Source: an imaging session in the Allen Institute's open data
# At rest, inhibitory neurons in visual cortex answer an image in pulses

The inhibitory neurons in this mouse's primary visual cortex had two ways of answering the same picture. While the mouse moved, they stayed active for as long as the picture was on the screen. While it sat still, they started to respond, gave up halfway through, pulsed again, and then sank below their starting level together before rebounding. A change of picture could break this resting pattern for one flash. And as a rest lengthened, a small separate set of inhibitory cells grew steadily more active over tens of seconds.

The session shows this well because the mouse largely stopped doing its task. It spent an hour alternating between running and sitting in front of an unvarying rhythm of images, with little licking or reward to confuse the comparison.

## The circuit and the experiment

Cortical inhibition comes from several families of cells. Parvalbumin cells inhibit the cell bodies of excitatory neurons, and somatostatin cells inhibit their dendrites. VIP cells mainly inhibit somatostatin cells. Neurogliaform cells, common near the surface, deliver slow, diffuse inhibition. This mouse, a 19-week-old female, carried the fast calcium indicator jGCaMP8s in inhibitory neurons generally. The families were therefore recorded together but not told apart, and every cell-type name attached to a result below is a guess.

Eight planes, each 400 µm wide, were imaged about 11 times a second at depths from 26 to 316 µm, from layer 1 to about the bottom of layer 2/3. They held 494 cells once apparent duplicates were set aside. Activity is given as ΔF/F, the percentage by which a cell's fluorescence exceeds its baseline, and changes in it are given in percentage points. A flash response is the rise 50–350 ms after image onset over the level just before.

The mouse was in training on a change-detection task. One of eight natural images flashed for 250 ms every 750 ms, 4,802 times in all, and a lick just after the image changed earned water. No flashes were omitted. The mouse answered 11 of 16 changes in the first five minutes but only 28 of the remaining 316. It ran (above 5 cm/s) during 34% of flashes and was at rest during 36%.

As expected from earlier work (Pakan et al., 2016), running excited most inhibitory cells. It raised activity in 430 of them (87%) and lifted the population mean from 8% to 28% ΔF/F. Repeated flashes excited 404 cells (82%). These counts fall to 323 and 270 after subtracting all the light from the neuropil, the mesh of labelled axons and dendrites around the cell bodies.

## 1. Rest cuts the visual response short

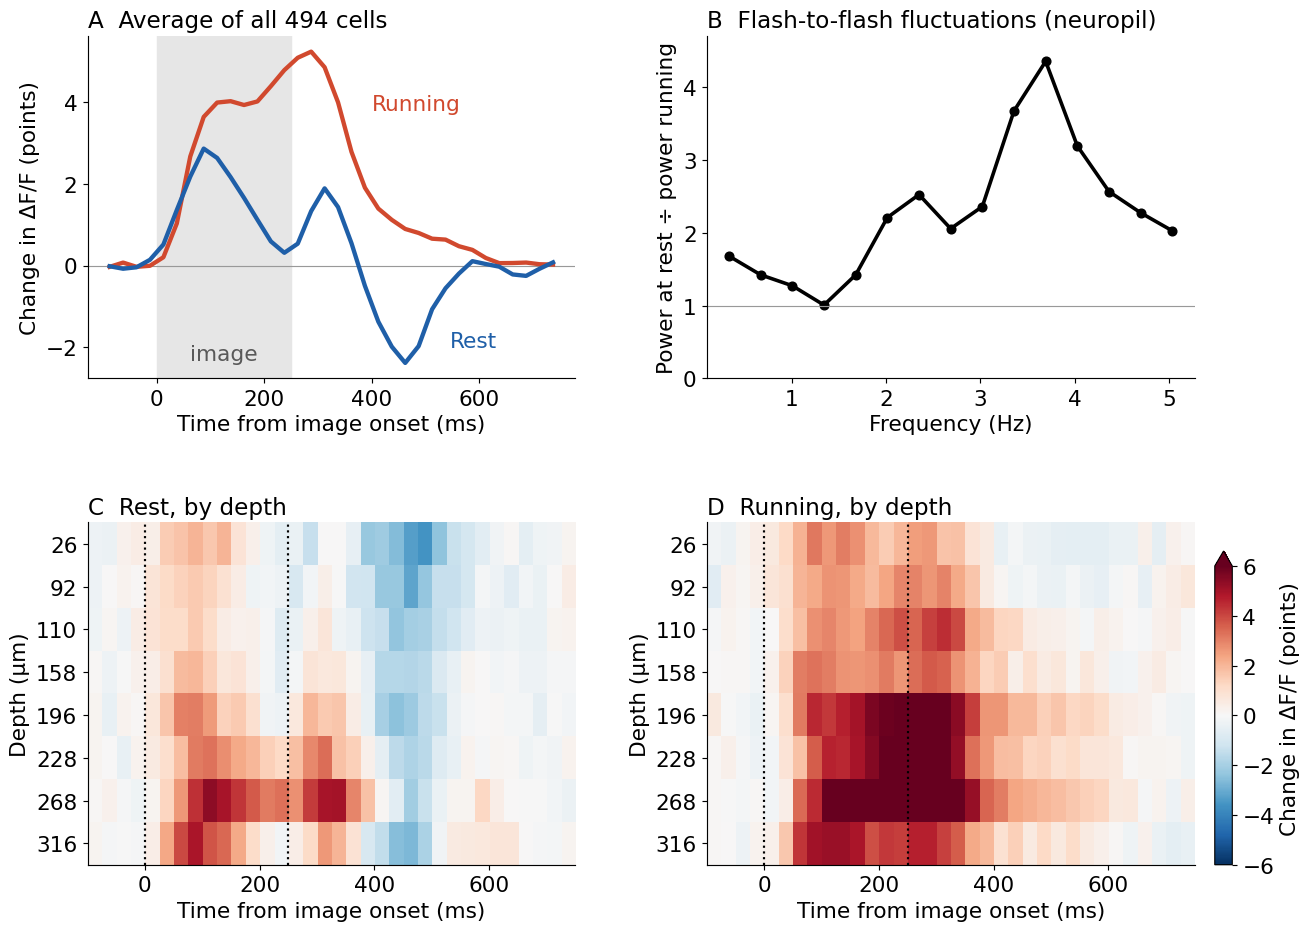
The two responses began alike (panel A). At 90 ms after image onset, the average cell had risen 3.5 points during running and 2.4 points at rest. Then they parted. By 230 ms, with the image still on, the running response had grown to 4.9 points while the resting response had collapsed to 0.5.

At rest a second pulse followed at about 310 ms, just after the image vanished. The population then fell 2.1 points below its starting level at 460 ms, or about half that if flashes after which the mouse stirred are included. It recovered by 590 ms, although nothing happened on the screen at that time. This rebound measured 2.0 points (95% interval 1.8–2.2). It was significant in 337 cells at rest, against 75 during running, when the average cell simply kept declining.

The dip and rebound occurred at all eight depths (panels C and D), with all eight images, and in every quarter of the hour. The rebound was present within three seconds of the last movement. It weakened with slight fidgeting, and shuffling at just 1–5 cm/s abolished it.

The neuropil carried the same pattern and could have leaked into the cells' signals. But with all of it subtracted, 95 of the 124 cells that stood out most brightly still rebounded. Their second pulse was weak, so that pulse may belong more to the neuropil.

The pulses came roughly a quarter of a second apart. Mouse visual cortex is known to produce a visually evoked 3–5 Hz oscillation that lowers responsiveness (Einstein et al., 2017) and has been tied to the loop between thalamus and cortex (Nestvogel and McCormick, 2022). Familiar stimuli promote a similar rhythm (Kissinger et al., 2018). One possible mechanism is that each flash sets this loop ringing in the resting animal. The dip looks more like a shared loss of excitation than one inhibitory class silencing another, because 70% of the cells fell together.

The evidence for a true oscillation is mixed. The flash itself lasts one cycle of a 4 Hz rhythm, so an onset response and an offset response, each followed by a pause, could draw the same curve. Indeed, the running response also peaked just after the image vanished. In favour of a rhythm, neuropil fluctuations that were not locked to the flash were stronger at rest across a broad band, most of all near 3.7 Hz, where they had 2.4 to 4.4 times their running power at every depth (panel B shows 268 µm). Against it, the cell bodies showed no such excess.

## 2. The resting population still identifies the picture

Rest cut the mean flash response from 4.4 points to 1.3, yet the population remained specific about what it saw. Nearly all cells (483) were more active for some images than for others. The pattern of activity across cells identified which of the eight images was being repeated on 99.8% of held-out resting flashes and 99.9% of running flashes, where chance is 12.5%. Patterns learned during running identified resting flashes 99% of the time.

This pattern was mostly carried over from earlier flashes, perhaps simply as lingering calcium. The grey moment before a flash gave 98% correct. On the first flash after a change, the pattern still pointed to the old image 86% of the time, and it usually switched on the second. The fresh rise at each repeat was less informative, and it did suffer at rest, giving 53% correct against 68% during running.

Inhibitory activity is therefore patterned by the image, and the pattern survives a large change of state. The probable reason is that each interneuron samples a particular set of excitatory neighbours, while movement changes how strongly and how long those neighbours fire.

## 3. A few cells build up as rest continues

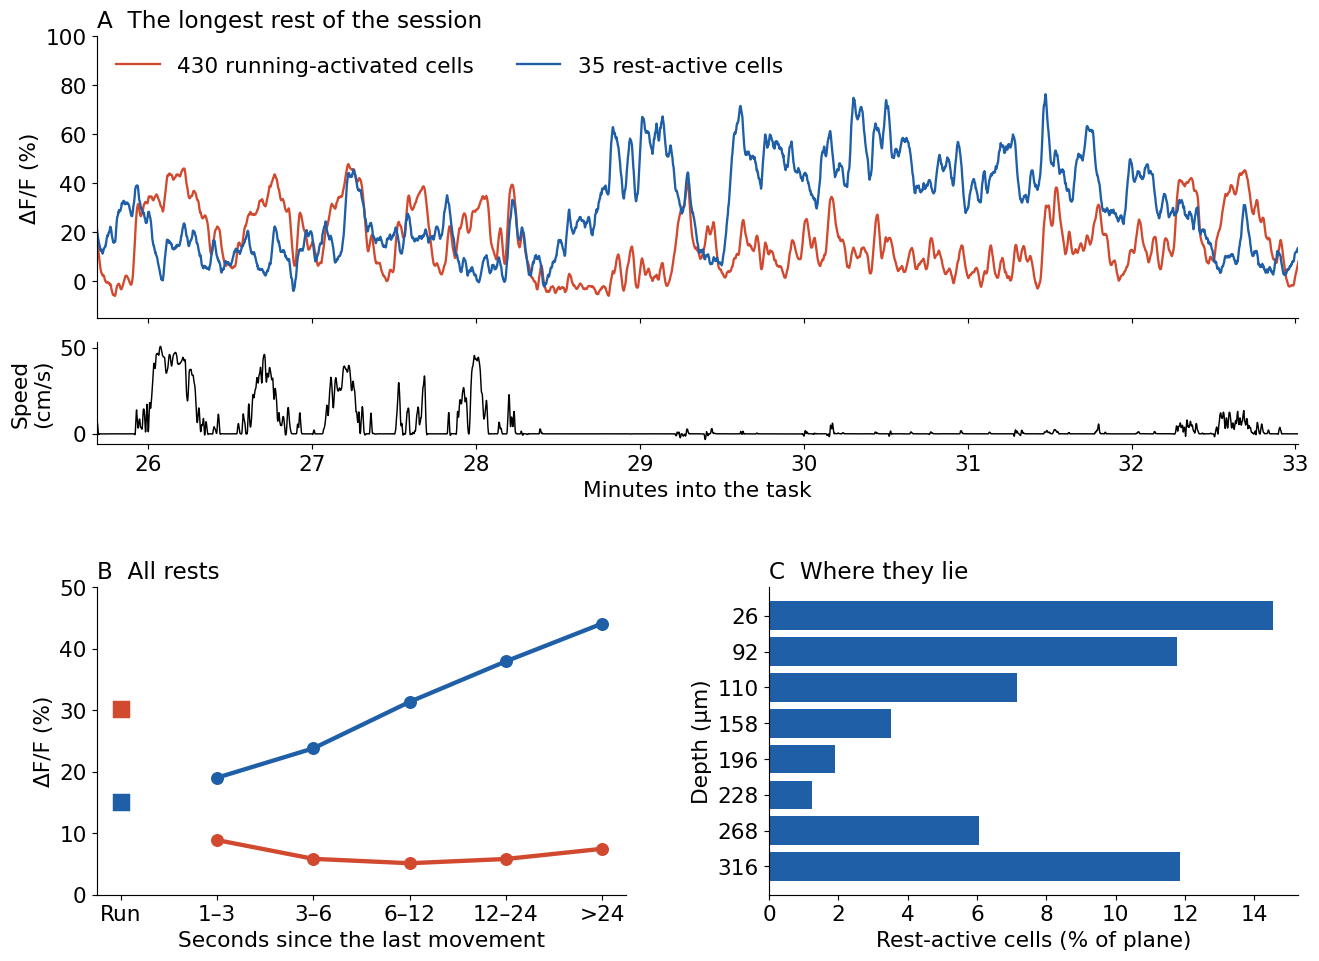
Thirty-five cells (7%) were more active at rest than during running, where about 12 would be expected by chance. They did not simply switch on when the wheel stopped. They averaged 15% ΔF/F during running, 19% in the first three seconds of stillness, 31% after 6–12 seconds and 44% after more than 24 seconds (panel B). The running-activated majority had meanwhile dropped and stayed low.

The climb appeared within 15 of the 18 rests that lasted over 20 seconds. Cells picked out in one half of the data showed it in the other half. Through one nearly unbroken four-minute rest the group stayed high for most of the time (panel A). These cells also took the largest part in the resting pulses, rebounding by 4.7 points against 1.7 in running-activated cells.

Most lay near the surface (panel C). They made up 11% of cells in the top 110 µm and only 2% between 158 and 228 µm. The 9% in the two deepest planes is less certain. More neuropil was subtracted there, and most of those cells drop out under the lighter correction used near the surface. The deep cells also levelled off within about ten seconds, while the superficial ones kept climbing.

Dimming by blood vessels is an unlikely explanation. For 27 of the 35, the nearest neighbouring cell was running-activated, and the neuropil around all 35 brightened with running. Before any neuropil correction, only about four in ten dimmed with running, nearly all of them superficial, but the climb during rest was still there.

Bugeon et al. (2022) identified interneurons by their genes after imaging them. Parvalbumin basket cells and certain neurogliaform, layer 1 VIP and somatostatin subtypes fired most in resting, oscillatory states, and such subtypes were the most tightly locked to the oscillation. The superficial cells here may be those neurogliaform or VIP cells. This session adds a time course: the response to flashes changes form within seconds of stopping, while these cells take tens of seconds to come on. A plausible cause is slowly ebbing acetylcholine or noradrenaline, but no pupil record was available to check arousal.

## 4. A new image breaks through, even without a lick

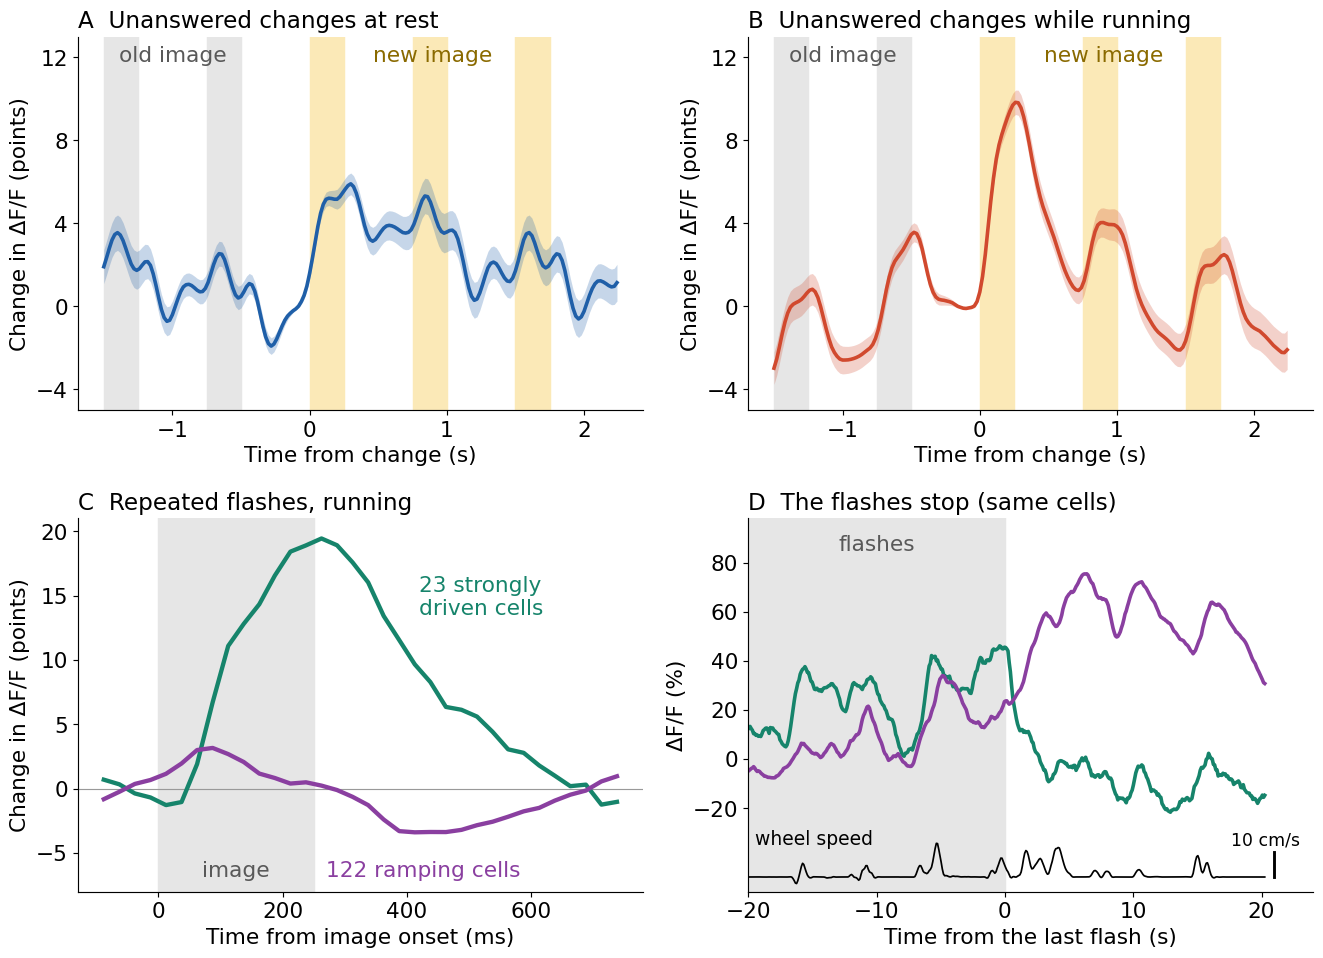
On 286 changes the mouse did not lick at all. The new image still evoked 6.7 points, against 2.9 for the preceding repeat. The response grew in 310 cells (63%) and shrank in none. With all neuropil subtracted, it still grew in 167. Sham changes, in which the image stayed the same, brought no increase.

The contrast was sharpest at rest (panels A and B). There a change raised the response from 0.7 to 5.5 points, while during running it went from 5.0 to 8.5. The change thus added a similar amount in both states, and resting cells answered a new image about as strongly as they answered an old one during running. The new image also prevented the mid-flash collapse. At 230 ms the resting population stood at 5.1 points instead of 0.5, and the later rebound was less than half its usual size.

The extra rise was spent in one presentation. The second flash of the new image added only 2.2 points, although to a level that was still raised, and the resting rebound was back.

The mouse often registered these changes. When running at about 27 cm/s, it slowed by 5 cm/s at an ordinary flash and by 12.5 cm/s at a change that it left unanswered. Its poor score probably reflects unwillingness to lick more than failure to see. Braking cannot explain the neural effect, which was at least as large with the wheel still.

The simplest mechanism is adaptation specific to the repeated image. A new image arrives through rested synapses, and their drive may be strong enough to override the resting pause. A true surprise signal could also contribute, and this task cannot separate the two.

Change over the hour was milder. From the first to the last third, the running response fell from 5.1 to 3.8 points, although the mouse also ran faster and the focus drifted. The resting response held steady (1.1 and 1.2). Image patterns learned in the first third were still 98% correct in the last.

## 5. A small deep group keeps responding at rest

Flash responses grew with depth, from 1.6 points in the upper 160 µm to a peak of 4.9 points at 268 µm. Twenty-three cells responded by more than 8 points, and 22 of these lay at 228 µm or deeper. They rose about 30 ms later than other excited cells and, during running, kept climbing until the image ended (panel C above).

These cells largely escaped the resting collapse. They responded by 12.0 points at rest and 13.3 during running, while the remaining cells gave 0.8 and 4.0. On average they had no rebound. Running still raised their overall activity, from about 9% to 27% ΔF/F, and the near-equal responses are partly a matter of selection. The 23 cells that responded best during running alone kept about 60% of their response at rest, which is still three times the share kept by the bulk of the population.

They also adapted more slowly. Their response to the second flash of a new image was still 2.5 points above the pre-change value, when the other cells had already dropped below theirs.

A late, growing response to a large image suggests somatostatin cells, whose excitatory inputs are known to strengthen during sustained firing. If that guess is right, dendritic inhibition continues to follow the picture at rest while much of the other inhibition lapses.

## 6. Superficial cells ramp between images and surge when the images stop

Few cells were plainly suppressed by flashes: 25 (5%), or 88 with all neuropil subtracted. Many more were out of step with them. During running, when there was no resting rebound to confuse matters, 122 cells (25%) climbed through the last part of the grey interval. They peaked about 90 ms into the next image and then fell until about 410 ms. These ramping cells made up 49% of the most superficial plane and 17% of cells below 190 µm. They ramped whether the mouse was speeding up or slowing down.

When the flashes ended for good, the two groups moved in opposite directions (panel D above). The strongly driven deep cells fell from 28% to −8% ΔF/F, lower than in any equally long stretch of the task. The ramping cells rose from 12% to 60% and stayed high for most of the remaining 20 seconds, with 115 of the 122 increasing. About three-quarters of the remaining cells rose too, but that group went only from 11% to 28%. The mouse did not lick. It took a few steps at first, but its mean speed barely changed (1.4 to 1.8 cm/s), and no stretch of the task with similar movement had taken the ramping cells above 48%.

VIP cells in this task are known to ramp between familiar images and to keep ramping when an image is withheld (Garrett et al., 2020). VIP and somatostatin cells also inhibit each other. A natural guess is that each flash drives the deep group, which pushes the ramping cells down, and that they escape when the flashes cease.

The blank period before the task looked similar. The deep group was quiet and the ramping cells were at least as bright as in the final surge, although running and still-unbleached indicator may have helped. The surge itself happened only once, and a burst of arousal could have contributed.

## 7. An apparent lick signal is mostly movement of the brain

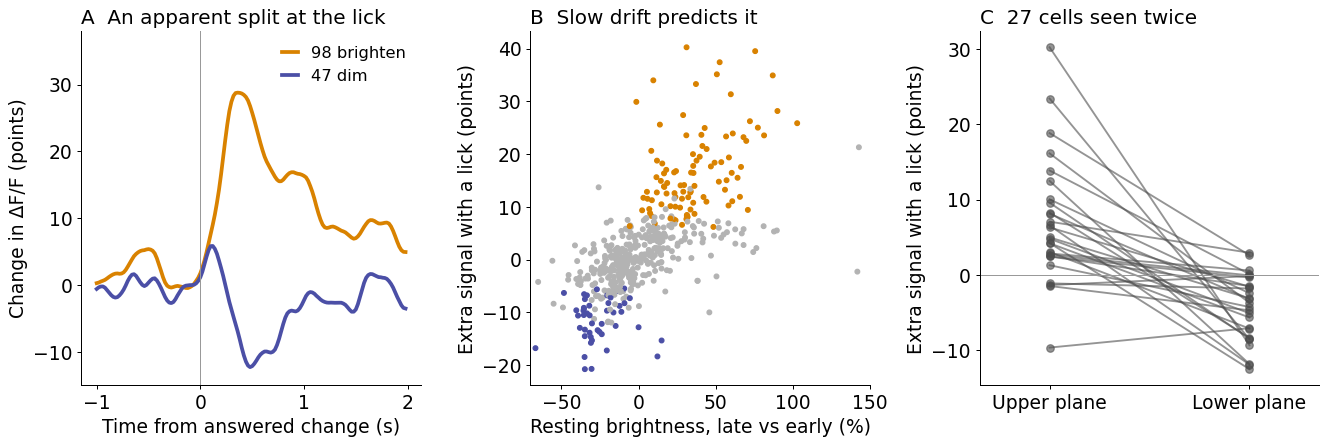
On the 39 answered changes, the population seemed to divide. Compared with unanswered changes, 98 cells brightened and 47 dimmed around the time of the lick (panel A). Unrewarded licks produced a similar pattern. It looked like two opposed inhibitory circuits for action.

Two observations argue otherwise. First, the focus apparently drifted during the hour, changing the typical cell's resting brightness by 18%. The cells that brightened with this drift were the ones that brightened at a lick (rank correlation 0.74; panel B). Second, 27 cells appeared in two neighbouring planes. Real firing should brighten both views of a cell. Instead, a lick typically brightened the upper view by 5.0 points and dimmed the lower by 3.7, and the upper view gained more in 25 of the 27 (panel C). The tissue evidently shifts vertically when the mouse licks. Real choice or reward signals may lie underneath, but this session cannot establish them.

The running effect, the slow build-up, the resting rebound and the final surge passed both checks. None was related to a cell's drift (correlations below 0.1), and the two views of a cell agreed on each (0.7–0.9). The change response was also unrelated to drift and appeared in both views, but it was usually larger in the upper one, so movement may add a little to it.

## What this session suggests

In this one mouse, state governed how strongly and how long inhibitory cells followed an image, while their image preferences largely persisted. Movement sustained the response, rest broke it into pulses, and a change of image restored it for a single flash. Flashes of different lengths would show whether the pulses are a true rhythm. Molecular identification would show whether the rest-active, ramping and strongly driven cells are distinct types.

